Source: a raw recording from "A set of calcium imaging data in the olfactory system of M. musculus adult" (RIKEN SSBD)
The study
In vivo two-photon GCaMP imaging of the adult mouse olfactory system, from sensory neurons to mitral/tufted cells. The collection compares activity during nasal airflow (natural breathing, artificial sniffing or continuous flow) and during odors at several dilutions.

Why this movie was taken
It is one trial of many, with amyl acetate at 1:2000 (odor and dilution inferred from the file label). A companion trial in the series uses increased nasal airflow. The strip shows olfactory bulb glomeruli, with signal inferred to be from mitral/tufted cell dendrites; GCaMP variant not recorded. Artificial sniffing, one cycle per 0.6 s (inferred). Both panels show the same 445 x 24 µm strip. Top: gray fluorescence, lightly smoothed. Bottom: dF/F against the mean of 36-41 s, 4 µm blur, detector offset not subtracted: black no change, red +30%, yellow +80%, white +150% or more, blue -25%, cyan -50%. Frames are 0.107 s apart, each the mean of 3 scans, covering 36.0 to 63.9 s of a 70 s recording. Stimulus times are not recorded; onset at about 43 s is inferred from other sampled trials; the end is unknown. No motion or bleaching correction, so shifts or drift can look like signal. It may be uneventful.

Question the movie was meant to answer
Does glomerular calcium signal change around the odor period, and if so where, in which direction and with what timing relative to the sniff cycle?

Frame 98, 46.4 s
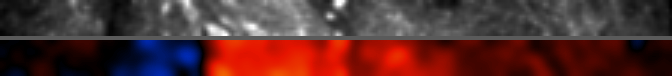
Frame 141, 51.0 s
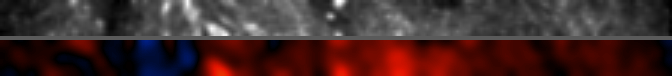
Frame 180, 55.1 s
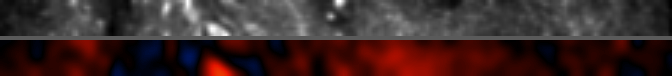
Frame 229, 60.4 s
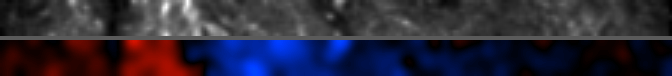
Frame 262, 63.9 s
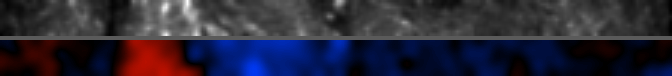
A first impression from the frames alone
After-depression seems to need both odor excitation and prior airflow drive, and does not scale with odor excitation alone. Seen, with values from the notes: the most strongly excited group (about 55%) ends only about 6% low. The far side, excited to about 50% but with a clearer pre-odor airflow rhythm, ends 13-20% low. The mildly excited, rhythmic near end sinks about 5%. The distant stretch was excited to about 17% but was nearly flat before odor, and it returns close to baseline. The patch has the largest airflow rhythm but was not excited, and it shows no depression. This revises the summary's statement that depression mirrors excitation. Inference: odor may adapt or presynaptically inhibit sensory axons that also carry airflow signals, so the visible loss is loss of airflow-driven calcium. That would be odor-to-airflow cross-adaptation in the same axons.

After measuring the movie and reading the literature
After odor, excited glomeruli barely follow the sniff
In this one trial, the three regions of olfactory bulb most excited by amyl acetate lost about 70% of their calcium ripple to each odorless sniff once the odor ended and sank below their starting brightness, while two regions nearby kept their ripple; the cause was not tested.

No odor replicate exists here, and the cause could not be tested: that needs sensory terminals and dendrites imaged in the same glomeruli, and airflow stopped after odor. The proposed odor x rhythm rule came out against the data.

Before the odor, parts of this strip of olfactory bulb brighten with every artificial sniff. The first reader saw some regions sink below their starting level after amyl acetate, and proposed that this needs both odor excitation and a prior airflow rhythm.

The first half stands. Group C rose about 60% and ended 20-31% low; D rose 74% and ended 12% low; weakly excited, non-rhythmic G and H ended 2-3% low; unexcited, rhythmic P ended 9% high. Right of x=200, prior rhythm predicts depth far better than odor strength.

The product rule does not. A has a product like C3's but hardly sinks. In the airflow companion, excited and rhythmic P barely sank, while almost non-rhythmic G and H sank about 6%.

The more direct finding is that the ripple itself collapses. In C, D and E it falls to 27-37% of its former size; 19 of 21 columns excited by at least 40% lose over half. A keeps 95% and P reaches 114%. The ripple is still there during odor, when it may be odor-driven, falls around odor end, and returns slightly by 64 s. Moderate excitation gives mixed results: 0 of 7 left columns but 3 of 4 right ones lose over half. After the airflow step only 3 of 42 measurable columns do, though stimulus strengths are not matched.

Processing is unlikely to produce this. Each frame averages three scans, which trims ripple slightly but equally before and after. Sniff frequency is unchanged and a model-free peak-to-peak measure agrees. The fixed baseline division cancels in the ratios. Detector offset and unresponsive background alter percentages, not ripple ratios. Shifts are at most about 0.08 um. The thin strip is a single plane, so small focus changes cannot be fully excluded, but the intact ripple in A and P argues against them.

I read this as a region-specific loss of sniff-locked response after strong odor drive. Sensory adaptation, bulbar inhibition and mitral-cell after-hyperpolarisation remain close rivals; C2's mean falls below its pre-odor troughs, so tonic activity may be lost too. Indicator nonlinearity may add to it.

The nearest paper I opened shows odor habituation and cross-habituation of glomeruli (PMC4585128). What is left as new is the loss of response to odorless airflow, in one trial. The likely source paper could not be read.

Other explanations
1. Bulbar inhibition or mitral/tufted after-hyperpolarisation, lowering tonic calcium and response together: about 38%. FOR: mean falls below the pre-odor trough; P moves oppositely (ripple 0.187, 0.154 early in odor, 0.223 after; mean +9%), which suggests lateral interactions. AGAINST: must be region-specific and last at least 8 s, which does not exclude it.
2. Indicator nonlinearity, a lower calcium level compressing the ripple: about 12% as main cause. FOR: mean and ripple fall together. AGAINST: the same D loses 71% of ripple with a 12% mean drop here, but 37% with an 8% drop in the companion; C1 loses 22% with a 14% drop there; a 10-31% mean range accompanies a similar ripple loss in C-E.
3. Residual odor, or a change in nasal airflow when valves close: about 5%. AGAINST: A and P keep the ripple at the same moment. Without an airflow trace it is not excluded for glomeruli with different airflow thresholds.
4. Focus, bleaching, motion or processing: about 4%.
The strict odor x rhythm product is a rival description rather than a cause: about 5% that it is the right law (A here; P, G, H in companion).

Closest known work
Nearest, PMC4585128 (opened, passages): 30 s of odor lowers later glomerular odor responses to about 70% of baseline at 1 min, with cross-habituation to a similar odor, attributed to reduced peripheral input. Same: history-dependent loss that transfers to another stimulus. Left as new: the second stimulus is odorless airflow, seen within seconds as a lost sniff ripple with a baseline drop.
PMC13116878 (opened, passages): airflow supports basal glomerular calcium; nostril plugging lowers it. Differs: no seconds-scale post-odor test in passages read.
PMC8474650 (opened, passages): bulb input and output compared during repeated odor; title says the bulb contributes to adaptation. Bears on rival 1.
PMC6597857 (opened, passages): clean-air responses in some superficial tufted cells; suppression visible only with ongoing activity. Same floor logic; not post-odor.
PMC3610170 (opened, passages): habituating sniff responses summed to model GCaMP2 time courses during odor.
PMC4672005 (opened, passages): adaptation across sniffs during odor.
PMC7335155 and PMC12506969, opened, passages: odor antagonism; airflow discrimination; neither shows this in passages read.
PMC6596515 (airflow patterns in the bulb): tried, not in the open collection.

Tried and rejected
Odor x rhythm product: no better than odor alone over all columns and fails across regions. Ripple loss as a universal predictor: best over all columns in both movies (0.69, 0.62) but not right of x=200 (0.54 against rhythm 0.74; companion -0.63). Odor strength as a sole predictor of ripple loss: contradicted by A. Purely phasic account from decay constants: inconsistent between trials. Motion, saturation, repeated frames and a changed sniff frequency: rejected. Depression in A: within its drift. Scripts in checks failed on syntax and were rerun as 14 and 15.

